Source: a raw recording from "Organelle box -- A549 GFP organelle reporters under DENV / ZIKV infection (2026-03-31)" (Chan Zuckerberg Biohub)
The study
Live A549 human lung adenocarcinoma cells, each well carrying one GFP-tagged organelle marker, are imaged every 6 h under four conditions: two uninfected replicate wells, Dengue-infected and Zika-infected. With this marker there are 9 Zika fields (well D6), 9 Dengue fields (C6) and 17 uninfected fields (A6, B6).

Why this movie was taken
It is one field of the Zika-exposed well in this systematic collection, not chosen for what it shows, and may be uneventful. Left panel: GFP-RAB11A, a marker for recycling endosomes, as a maximum projection that may not span the full cell depth. Right panel: label-free phase of the same field, one plane. Only 4 frames, at 0, 6, 12 and 18 h after the first; filming began a few hours after virus addition (exact time and dose not given). Scale 0.352 µm per pixel. Contrast is fixed, gamma 0.7; the brightest parts can saturate. Bleaching, drift and focus are uncorrected. No channel shows which cells are infected, and cells can move, divide or detach unseen between frames. Fields of one well may overlap and are not independent replicates.

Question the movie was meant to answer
In a Zika-exposed well, do RAB11A distribution or brightness, and cell shape or number, change over 18 h, and how does this compare with Dengue and uninfected wells?

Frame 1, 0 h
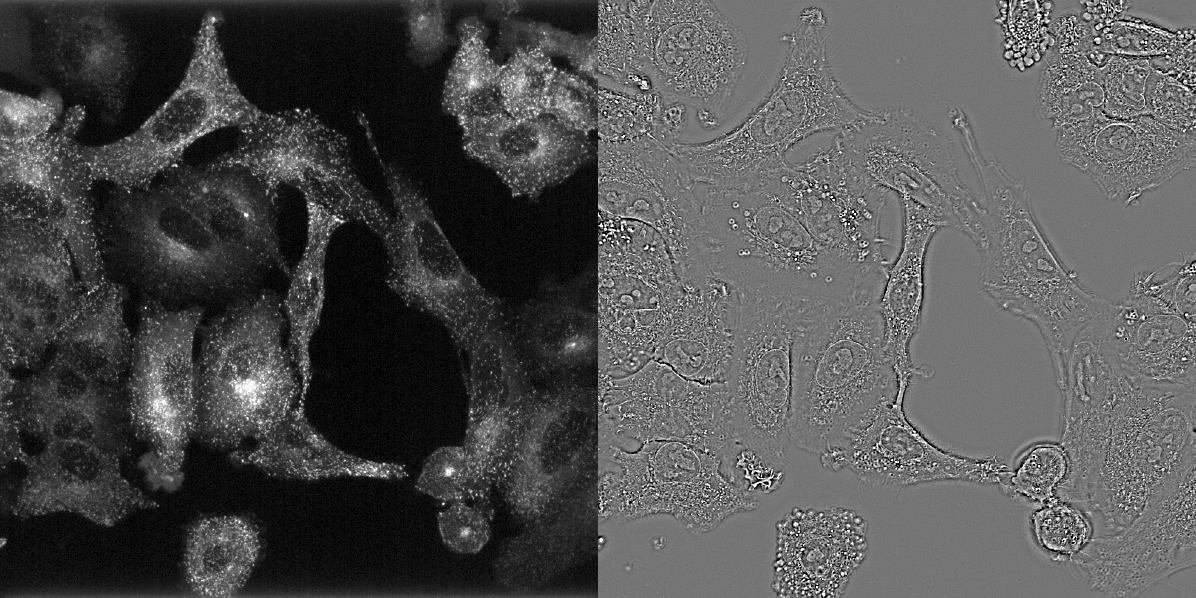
These A549 lung epithelial cells are running an active recycling system, in which RAB11A, a small GTPase on recycling endosomes, helps return internalised receptors and adhesion proteins to the plasma membrane. In other cells, these endosomes either spread widely or gather near the centrosome, moving along microtubules and actin (PMC9124743). Zika replicates on ER membranes and leaves through the secretory route. Work on the related West Nile virus implicates recycling endosomes in particle export, so infection could plausibly alter this compartment. The experiment tests whether RAB11A or cell shape and number change.

Most cells appear attached and spread in a subconfluent layer. RAB11A marks many small puncta throughout the cytoplasm and is weaker over nuclei. Two neighbouring cells also concentrate it in a dense cluster, probably the pericentrosomal recycling compartment, while an elongated cell carries many puncta into its protrusion, perhaps supplying membrane to that end. A broad, dim territory nearby holds two nuclei, each with RAB11A gathered at its side, so it is either two flat cells or one binucleate cell; it has fewer distinct puncta and more diffuse signal, so organisation and reporter level already vary.

Two adjacent round cells, each with a compact bright RAB11A spot and still touching at a narrow point, may be daughters of a recent division, though detaching cells could look similar. A few shrunken, blebbed or vesicle-rich cells suggest stress or death. None of this identifies infection, because uninfected cultures also contain such cells.

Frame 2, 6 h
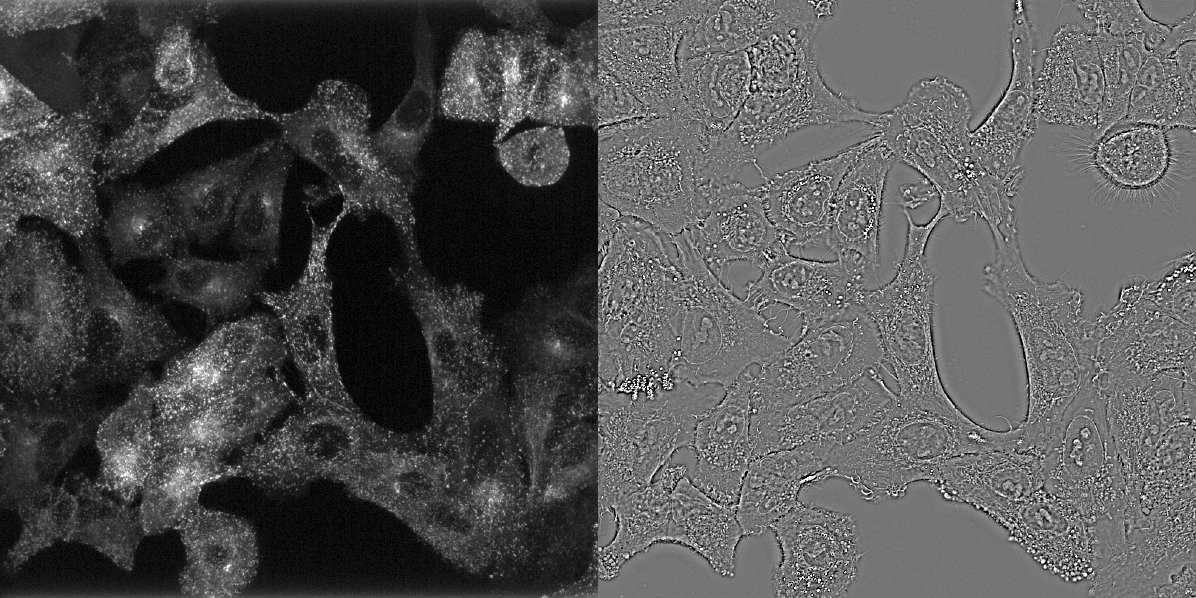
The layer is still growing and moving, with no field-wide collapse or clumping of RAB11A compartments. Where the dim, broad territory held two nuclei at 0 h, four smaller dim cells now sit, so both nuclei probably went through division. The neighbouring bright patch now has about four perinuclear RAB11A clusters instead of two, suggesting divisions there too, with each daughter re-forming a recycling compartment. Inheritance of reporter level would explain why dim and bright families stay distinct.

The adjacent round pair is gone and spread cells occupy its place, favouring daughters that flattened, although detachment is possible. Beside the bright cluster of cells across the gap, where a flat cell with a perinuclear RAB11A focus lay at 0 h, a rounded cell now bristles with retraction fibres, as cells entering mitosis do. Its RAB11A is scattered as puncta with no dominant cluster. In other cells, membrane recycling slows sharply from prophase and internalised membrane accumulates in endosomes until anaphase (PMC2198941), so a scattered recycling compartment fits mitosis.

The elongated cell has broadened, forked and grown a side process, with RAB11A puncta reaching its tips, perhaps recycling membrane and adhesion proteins there. Zika has no visible effect yet, but infected cells cannot be identified.

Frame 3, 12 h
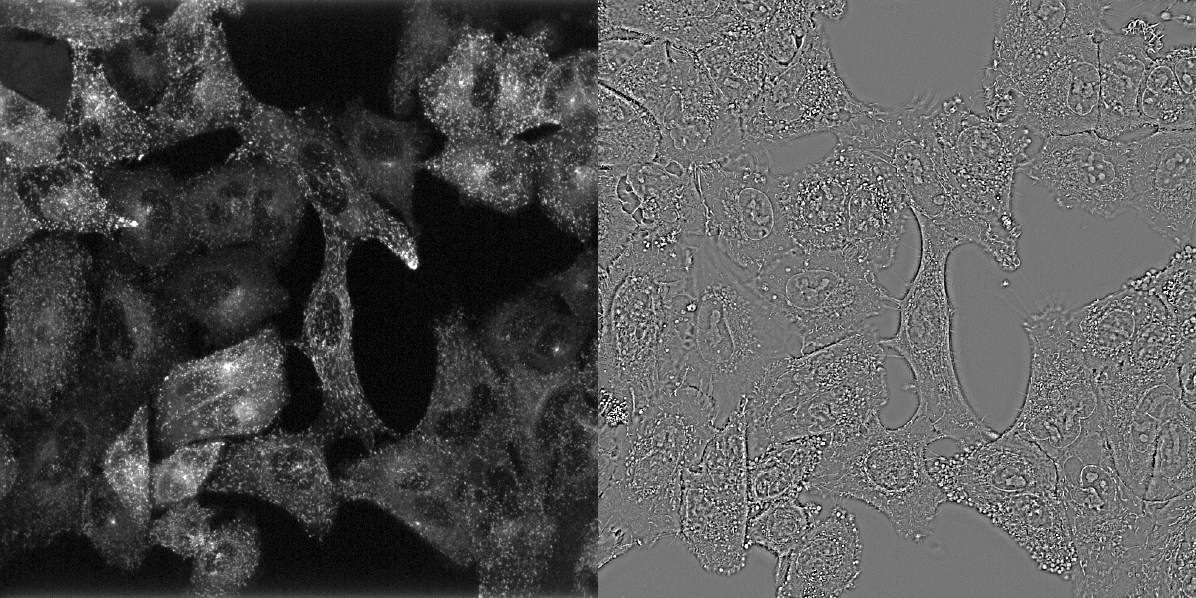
The bright RAB11A family has begun to contract. Three units that lay broad and joined at 6 h have drawn in, opening gaps between them, and their summed outline has fallen by about a third (roughly 2,800 to 1,900 µm²). The larger pair keeps two perinuclear RAB11A clusters, while in the smallest cell a faint RAB11A outline already surrounds a round region. Dim neighbours do not shrink in step, so the cause is probably local, whether stress, reporter burden or infection.

The cell that rounded at 6 h most likely completed mitosis: two flat cells now occupy its site, each with a RAB11A cluster beside the nucleus, so the recycling compartment probably regathered as the daughters spread. Migration of neighbours into the site remains possible.

The cell that bridged the central gap has lost its far contact and drawn back into a blunt arm, with RAB11A packed at its tip and granular vesicles nearby in phase. Another cell, beside the dim family, also has a bright tip. Recycling carriers may be piling up in a retracting tail, or supplying a new protrusion; frames six hours apart cannot separate these.

In the elongated cell, RAB11A forms short streaks along the long axis, suggesting tubules or carriers on aligned microtubules, though motion during acquisition could stretch puncta. Across the field I see no general redistribution or cell loss.

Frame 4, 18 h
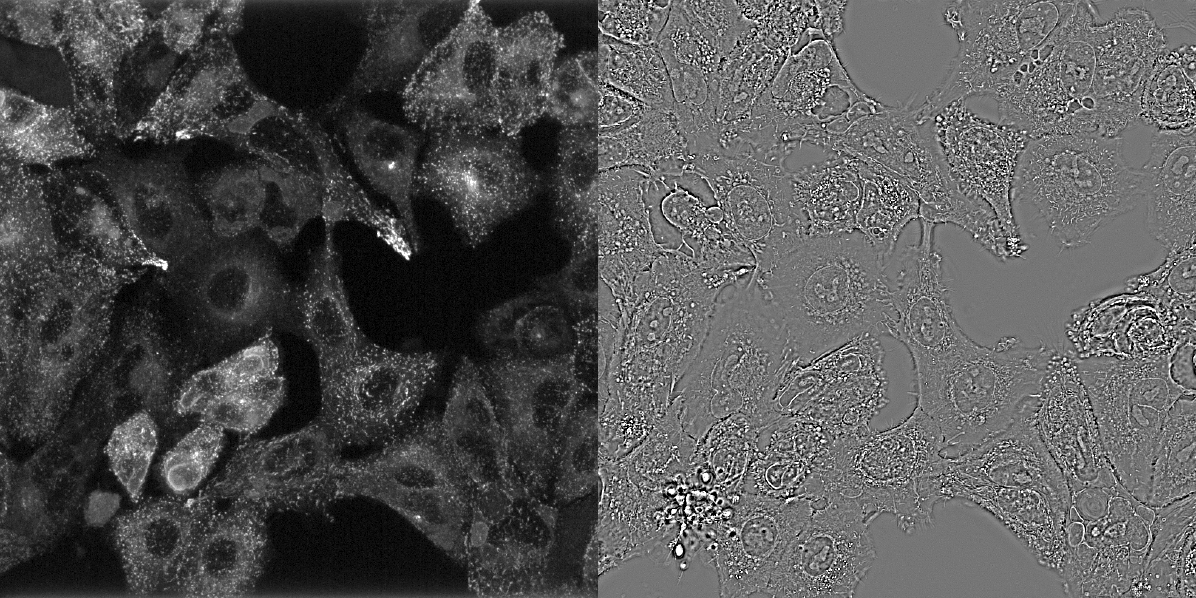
The bright RAB11A family goes on contracting, the clearest stress-like change: its cells now cover about half their 6 h area. The pair's perinuclear clusters have become less distinct, while curved RAB11A-positive outlines encircle round or elongated regions. In phase these match sharp contours, several resembling folded nuclei, although one enclosed region is as bright as the rest of its cell, so vacuoles or infolded membrane remain possible. The cells are brighter per area, yet their summed signal has fallen since 6 h, so thickening rather than more RAB11A probably explains the brightness. Among a burst of blebs and fragments beside them, probably a dying cell, lies a dim, smooth body with few puncta, perhaps its remnant.

Contraction is not confined to bright cells. At the right, where two dim cells lay, there is now a compact, folded body with a RAB11A arc around a round region. Two members of the dim family, vesicle-rich in phase, have lost most distinct puncta without shrinking much.

Elsewhere the layer remains spread. The elongated cell's territory has broadened and now holds two nuclei, suggesting division, since its neighbours still hold their places. The blunt arm's RAB11A-rich tip has barely moved; the other bright tip lies almost 20 µm from its earlier position, on a cell that has itself drawn in, so cells can keep or rebuild this accumulation.

Zika could drive the contraction and death, since it rounds A549 cells from about a day after infection (PMC9431523), but culture stress could too: the uninfected fields I compared contain RAB11A-rich tips and blebbing cells.

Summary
RAB11A-positive recycling endosomes return internalised membrane and adhesion proteins to the surface, and here their arrangement follows each cell's division, spreading and movement. At 0 h RAB11A sits in scattered puncta, with dense perinuclear clusters in a bright pair. By 6 h the dim territory with two nuclei has probably become four cells, the bright patch holds about four clusters, and a cell has rounded with its RAB11A dispersed. By 12 h two flat cells with perinuclear clusters occupy that cell's site, so the compartment probably scatters for mitosis and regathers afterward. RAB11A also packs into the tip of a blunt arm and of a second cell, and both cells still have such tips at 18 h. The bright family starts contracting by 12 h and covers about half its 6 h area by 18 h, when its clusters are less distinct and RAB11A outlines round regions. A neighbour has by then broken into blebs, probably dying, and a dim body elsewhere is also compact and folded. Most of the layer stays attached and spread throughout.

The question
Partly. RAB11A distribution and cell shape do change, but locally: clusters at probable division sites (0–12 h), bright tips (12 and 18 h), contraction of the bright family (12–18 h) and one probable death (18 h). Typical brightness within the cell-covered area stays about constant; the contracted cells are brighter per area while their summed signal falls. A rough count of discernible nuclei rises from about 30 to about 40, and the area with RAB11A signal from 59 to 74%, so growth outweighs loss, although cells cross the field edges.

I compared one more Zika field, one Dengue field and three uninfected fields. None shows a consistent change in typical brightness. Signal-covered area grew to 76% (from 54%) in the other Zika field, 89% (from 61%) in Dengue, and 74–93% (from 42–57%) in uninfected fields. Slower growth in the Zika well is therefore possible, but starting density differed and fields of one well are not replicates. RAB11A-rich tips, rounded cells with scattered RAB11A, and blebbing cells also occur in uninfected fields, so none of these marks Zika. Infected cells are unmarked, and in other work Zika's rounding of A549 cells starts only around 24 h (PMC9431523), so effects may come later.

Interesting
1. RAB11A accumulates at cell tips at 12 and 18 h, in this well and in both uninfected wells, so it is probably ordinary behaviour of moving A549 cells. Carriers may be stalling in retracting tails or delivering integrins to protrusions. The accumulation is clear; its function is a guess. Imaging every few seconds with microtubule and integrin labels, plus nocodazole, would test this.

2. The bright family contracts together from 12 h while most of the dim family stays spread. High reporter expression may burden cells, or related cells may share an infection. The compact dim body at 18 h argues against brightness as the only cause. Confidence is low with one family of each kind. Plotting early brightness against later contraction across all wells, then staining for Zika envelope protein, would separate these.

3. RAB11A-positive curved outlines surround round regions in contracted cells, faintly at 12 h and clearly at 18 h, in a dim body as well as bright ones. Several match contours in phase that look like folded nuclei; vacuoles or infolded membrane remain possible. The outlines are fairly clear, their identity is not. Confocal stacks with nuclear, plasma-membrane and lysosomal dyes would identify them, and scoring all uninfected fields would show whether they are Zika-specific.

